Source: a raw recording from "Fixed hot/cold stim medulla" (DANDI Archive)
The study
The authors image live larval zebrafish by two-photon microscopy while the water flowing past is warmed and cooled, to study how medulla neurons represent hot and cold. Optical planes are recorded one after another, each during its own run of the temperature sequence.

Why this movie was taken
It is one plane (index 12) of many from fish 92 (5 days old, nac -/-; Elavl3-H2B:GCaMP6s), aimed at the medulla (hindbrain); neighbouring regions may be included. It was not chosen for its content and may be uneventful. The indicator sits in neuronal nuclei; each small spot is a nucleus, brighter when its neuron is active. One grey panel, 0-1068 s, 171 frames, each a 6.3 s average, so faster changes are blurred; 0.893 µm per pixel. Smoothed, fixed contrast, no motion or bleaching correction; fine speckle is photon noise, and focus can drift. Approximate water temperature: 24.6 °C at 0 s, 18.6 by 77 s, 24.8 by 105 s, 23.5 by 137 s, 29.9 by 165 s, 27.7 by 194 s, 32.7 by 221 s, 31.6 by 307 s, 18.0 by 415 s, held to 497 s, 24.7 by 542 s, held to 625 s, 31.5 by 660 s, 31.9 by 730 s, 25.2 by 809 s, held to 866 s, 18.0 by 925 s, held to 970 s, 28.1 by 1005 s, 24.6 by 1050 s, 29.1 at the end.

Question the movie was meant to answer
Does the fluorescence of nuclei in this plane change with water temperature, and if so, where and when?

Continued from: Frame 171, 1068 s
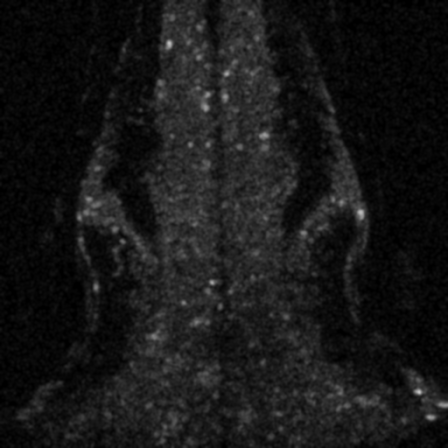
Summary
Skin thermosensory neurons are known to project into the larval zebrafish hindbrain, and here H2B-GCaMP6s reports hindbrain firing as slow nuclear calcium. Cooling was the strongest drive. In all three deep coolings, largely the same nuclei of the narrow medulla, mid-hindbrain, pockets and lateral broad part brightened, most steeply below about 22 °C, peaking at about 75, 408 and 924 s. Most dimmed during the 18 °C holds (408–465 and 930–967 s), suggesting adaptation or sensitivity to falling temperature. A smaller, reproducible medullary set persisted until rewarming and was lost quickly (497–515 and 974–986 s), when the water had warmed by only a few degrees. Cooling from heat to about 25 °C (754–804 s) also recruited neurons, without deep cold. Another medial set was active near 24–26 °C, through the hold to about 628 s, and fell quiet as the water warmed toward 29 °C. Heat signals were weaker; one outlasted a minute (214–283 s), but their onsets coincided with plane shifts (214, 653 and 704 s). Shifts at 69 and 402 s accompanied real cold surges. At 710 s the whole tissue became nearly twice as bright and stayed so, probably an optical change, so brightness before and after must not be compared directly.

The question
Yes for cooling, unresolved for heat. The best evidence is the third deep cooling: many nuclei brighten in place by 911 s, dim during the hold to 967 s and are mostly lost on rewarming by 986 s. Allowing for the step at 710 s, this response is no larger than the second one. Rises with each deep cooling also appear in a neighbouring plane and a more distant plane of this fish and in a second fish. Medial medullary activity near 25 °C follows either warming or cooling to that temperature, so it probably reflects level rather than change, although depth shifts go with it. Focal shifts, slow nuclear calcium, temperature effects on GCaMP, display saturation near 911–942 s and unrecorded movement prevent firm cell-by-cell tuning or thresholds without registered traces.

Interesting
1. Recruitment is nearly synchronous across regions. In the second cooling the medulla leads the pockets by some 10–20 s, but in the third every region passes half of its rise at about 905–911 s. This favours a shared, accumulating drive over a fixed relay from medial medulla to lateral neurons; I am moderately confident. Registered volumetric imaging with varied cooling rates and steps would separate threshold from delay.

2. Most neurons adapt in steady cold while a medullary set persists, suggesting separate change and level signals. I am fairly confident, as two holds show it with many of the same nuclei, although drift and slow calcium blur the division. The persistent cells lose nearly half of their signal by 980 s, after about one degree of warming, so they may also sense direction. Long holds at several temperatures, faster cytosolic indicators and regression against temperature and its derivative could test this.

3. Surges occur near 19–21 °C in all three deep coolings, twice with a displacement of the brain, and medullary nuclei pulse in nearly steady heat at 653–704 s. Struggling at noxious extremes could link sensory and motor activity, but thermal displacement is an alternative, so confidence is low. Simultaneous tail or motor-nerve recording, paralysis and an activity-independent nuclear marker would distinguish these.

